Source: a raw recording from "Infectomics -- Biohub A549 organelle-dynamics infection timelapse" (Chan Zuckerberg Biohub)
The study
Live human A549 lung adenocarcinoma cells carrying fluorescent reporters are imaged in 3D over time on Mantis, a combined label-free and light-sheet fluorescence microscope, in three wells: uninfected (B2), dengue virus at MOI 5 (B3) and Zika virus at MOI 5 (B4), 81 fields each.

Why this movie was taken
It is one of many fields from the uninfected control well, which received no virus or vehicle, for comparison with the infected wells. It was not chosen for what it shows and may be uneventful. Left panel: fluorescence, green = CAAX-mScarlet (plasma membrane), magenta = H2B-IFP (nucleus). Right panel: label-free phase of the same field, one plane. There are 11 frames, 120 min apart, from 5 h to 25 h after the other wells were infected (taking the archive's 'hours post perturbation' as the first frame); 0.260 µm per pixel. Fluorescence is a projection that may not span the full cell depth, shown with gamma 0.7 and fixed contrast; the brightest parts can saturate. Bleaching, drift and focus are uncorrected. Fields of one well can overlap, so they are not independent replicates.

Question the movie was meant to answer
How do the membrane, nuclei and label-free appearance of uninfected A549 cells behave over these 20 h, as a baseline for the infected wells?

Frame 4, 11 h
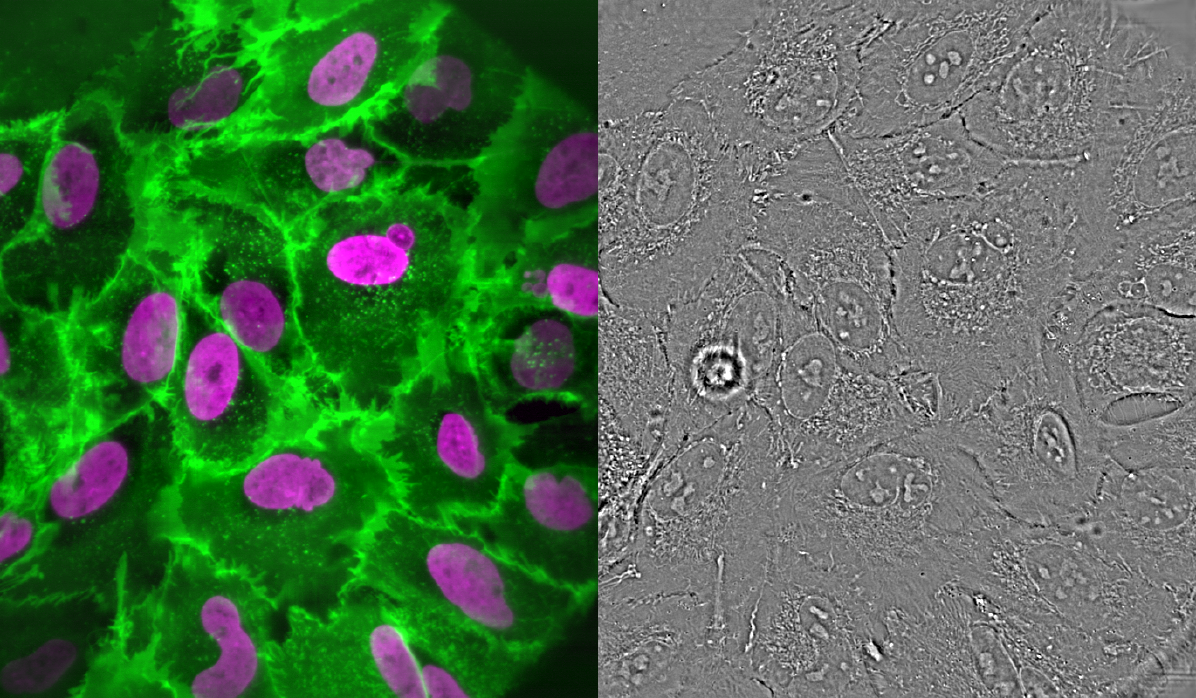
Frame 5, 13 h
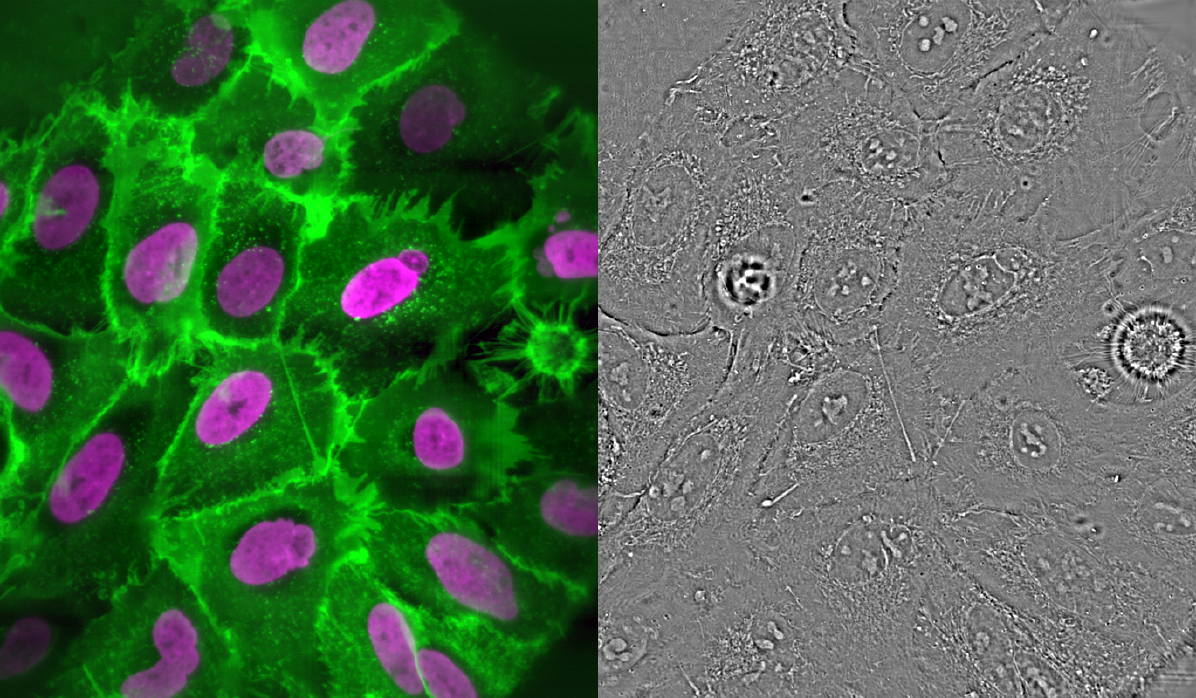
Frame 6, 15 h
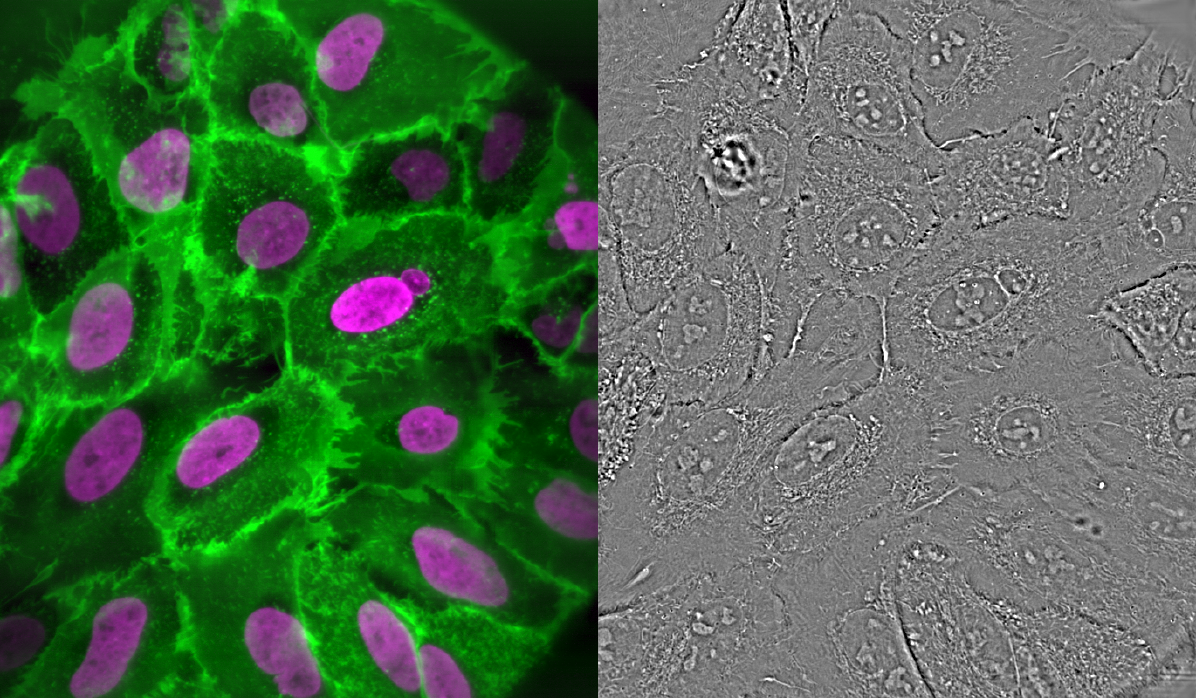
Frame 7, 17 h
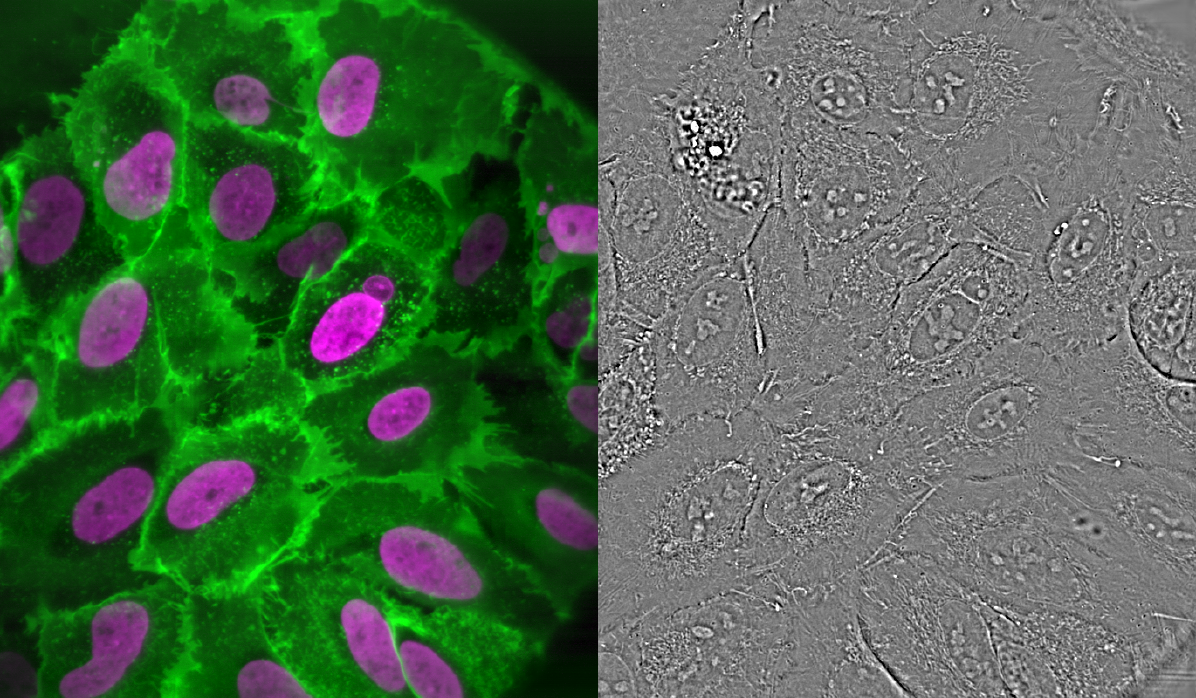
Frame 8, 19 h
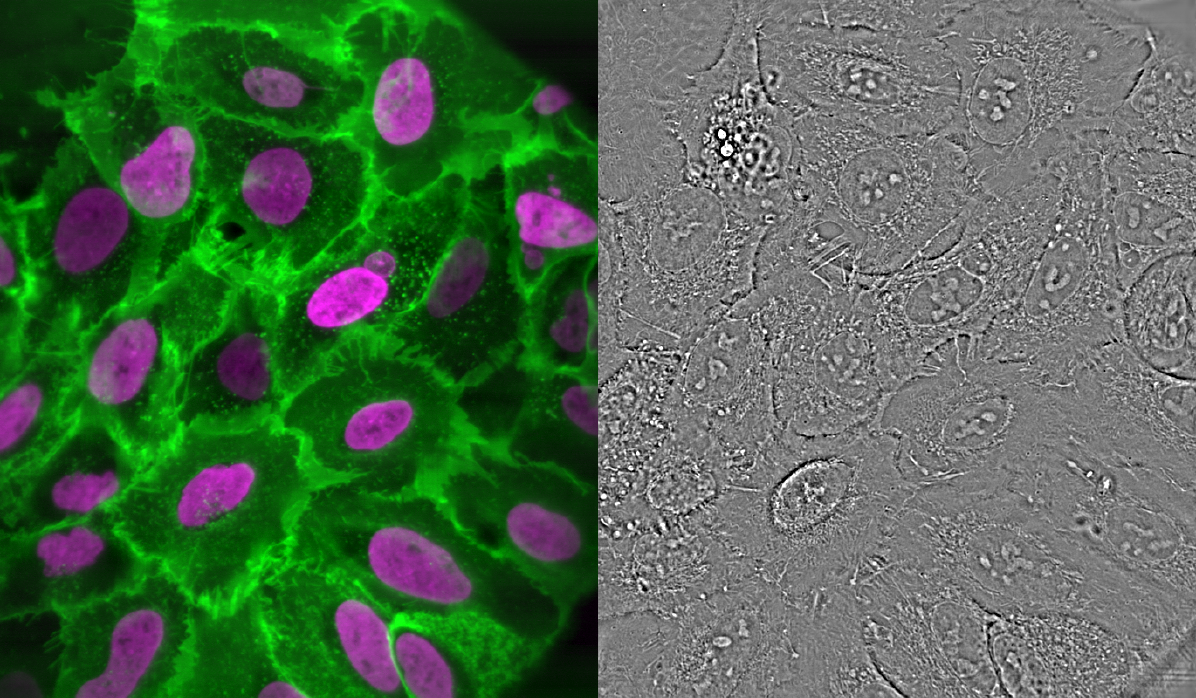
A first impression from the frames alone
A nucleus can narrow, become starkly refractile for about one or two frames, then relax without division or death, possibly in two different cells. Frames: at 19-21 h the lower-left nucleus has a sharp, lens-like phase outline, a smaller projected area and H2B-poor hollows; by 23 h it has re-expanded and the outline is gone. At 11 h a similar sharp lens in phase appears to coincide with the narrow H2B nucleus of a presumed daughter, which is rounder and unremarkable at 13 h. The notes treat these as unrelated and place the 11 h lens mainly at a gap beside another cell. Inference: A549 nuclei may pass through a recurrent, reversible compact or thickened state, from actomyosin squeezing, cell-volume loss or lifting of the nucleus through the phase plane. A rounding check based on phase alone could score it as early death or infection. Two examples cannot establish a common mechanism, and the first may simply follow mitosis.

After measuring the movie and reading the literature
One nucleus briefly shrinks in outline, then recovers
In one uninfected lung cancer cell the nucleus looked smaller, notched and sharply outlined for two frames and then regained its size without division or death, perhaps because it stood taller, tilted or shifted in depth; a second proposed case does not stand out from ordinary nuclei.

Height, tilt and volume, which the mechanism depends on, cannot be measured here: the movie gives one phase plane and a fluorescence projection that may miss part of the cell. A depth shift could therefore produce part or all of the smaller outline, though it would not by itself explain the notch.

What is seen, in one of the two cells proposed, is clear. Between 17 h and 21 h the lower-left nucleus loses over a third of its projected area (267 to 167 um2) and by 23 h it is 283 um2; a second threshold gives the same course. For two frames it has a strong phase rim, the strongest and fifth strongest of 534 nuclear detections away from open gaps in six movies. The H2B 'hollow' is a one-sided notch lying under a cluster of membrane-reporter puncta. The rest of the field keeps its phase contrast, and a bright neighbour keeps its size and H2B level. The cell stays spread and is alive at 25 h.

The second case does not hold up. The 11 h lens does sit on the narrow daughter nucleus rather than on the nearby gap, but its rim is rank 116 of 534, part of it runs inside the nucleus, and the nucleus barely relaxes afterwards. Its H2B level also rose as it narrowed, unlike the first cell. So a recurrent state shared by two cells is not shown. None of five other movies contains a case of similar strength; two look-alikes chosen by eye in a Zika-well movie are unremarkable where measured. No rate and no infection effect can be claimed.

For the first cell, a nucleus that briefly stood taller or tilted is my preferred reading, at about 50%, because H2B brightness stayed flat as area fell and the notch is a genuine shape change. A depth shift is the main rival. Evidence against my reading includes the fall in integrated H2B, a membrane edge that is no sharper on average than at other times, and a membrane line that is brighter at 23 h with no lens. True compaction is unlikely but the projection tests it poorly. Actomyosin squeezing is untested.

There is no source paper. Reversible infolding and rounding of epithelial nuclei, including transient wrinkles in untreated cells, is already described in PMC13650492. What is left as new is one A549 example with a label-free lens in a cell that stayed spread. The archive's 3D volumes could settle height against focus.

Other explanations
1) Nucleus shifted in depth through the fixed plane and slab, with the notch incidental: about 33%. For: integrated H2B 1922, 1576, 1222, 2284 at frames 7-10; one plane shown. Against: core H2B does not dim, and the notch is new. The integral alone does not decide: a metaphase plate gives 728 (23% saturated) against 1178 for one daughter. 2) True compaction or volume loss: about 8%. For: smaller area. Against: flat core H2B; but in a maximum-like projection this is an insensitive test. In cell A core H2B does rise 0.444 to 0.535 as it narrows, then stays 0.517 when wider, so A does not follow B's pattern. 3) Global focus, drift or display artefact: about 3%. Against: whole-field phase SD constant; a bright neighbour keeps 234-251 um2 and core H2B 0.75-0.79 over frames 6-10. 4) Fold or fluid pocket over or under the nucleus: about 6%; the frame 4 gap has a similar outline, but B's oval is filled by nucleus and puncta. 5) Death or division: not seen up to 25 h.

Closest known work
PMC13650492 (opened, passages): nearest. Epithelial cells: rounding raises nuclear height, lowers cross-sectional area and makes inward folds, reversed on respreading; in untreated low-density MCF10A, wrinkles come and go as neighbours approach and leave. Same: reversible infolding in living, unperturbed cells and, with rounding, reduced area. Differs: not A549 in the passages read, lamin B1 and z-stacks, no label-free lens, and cells round or crowd, whereas B stays spread. PMC10308086 (opened, passages): spare lamina area lets nuclei change shape; also argues many deformations in spread cells do not relax by themselves, unlike B. PMC12910434 (opened, passages): tall wrinkled versus flat smooth endothelial nuclei at constant volume. PMC4726213 (abstract only): uniform nuclear height in monolayers.

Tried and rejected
Integrated H2B as proof of material leaving the slab: rejected, since metaphase loses it too. H2B edge width as a focus test: failed, most values not computable. Earlier detectors split B at its notch and favoured cell borders; they also ranked A 45th of 890, higher than the uniform measure does (116 of 534), which is the one now used because it excludes gap-side nuclei. Seeds in the a check table for 'B 11' and early 'B 4-5' are not used. Other area dips viewed: an edge-clipped nucleus (other7), a pre-mitotic rounding (other3) and a lobed nucleus (other2), none with the lens. The first version of this report treated A as a weak second case and the CAAX edge as support for a dome; both are withdrawn.

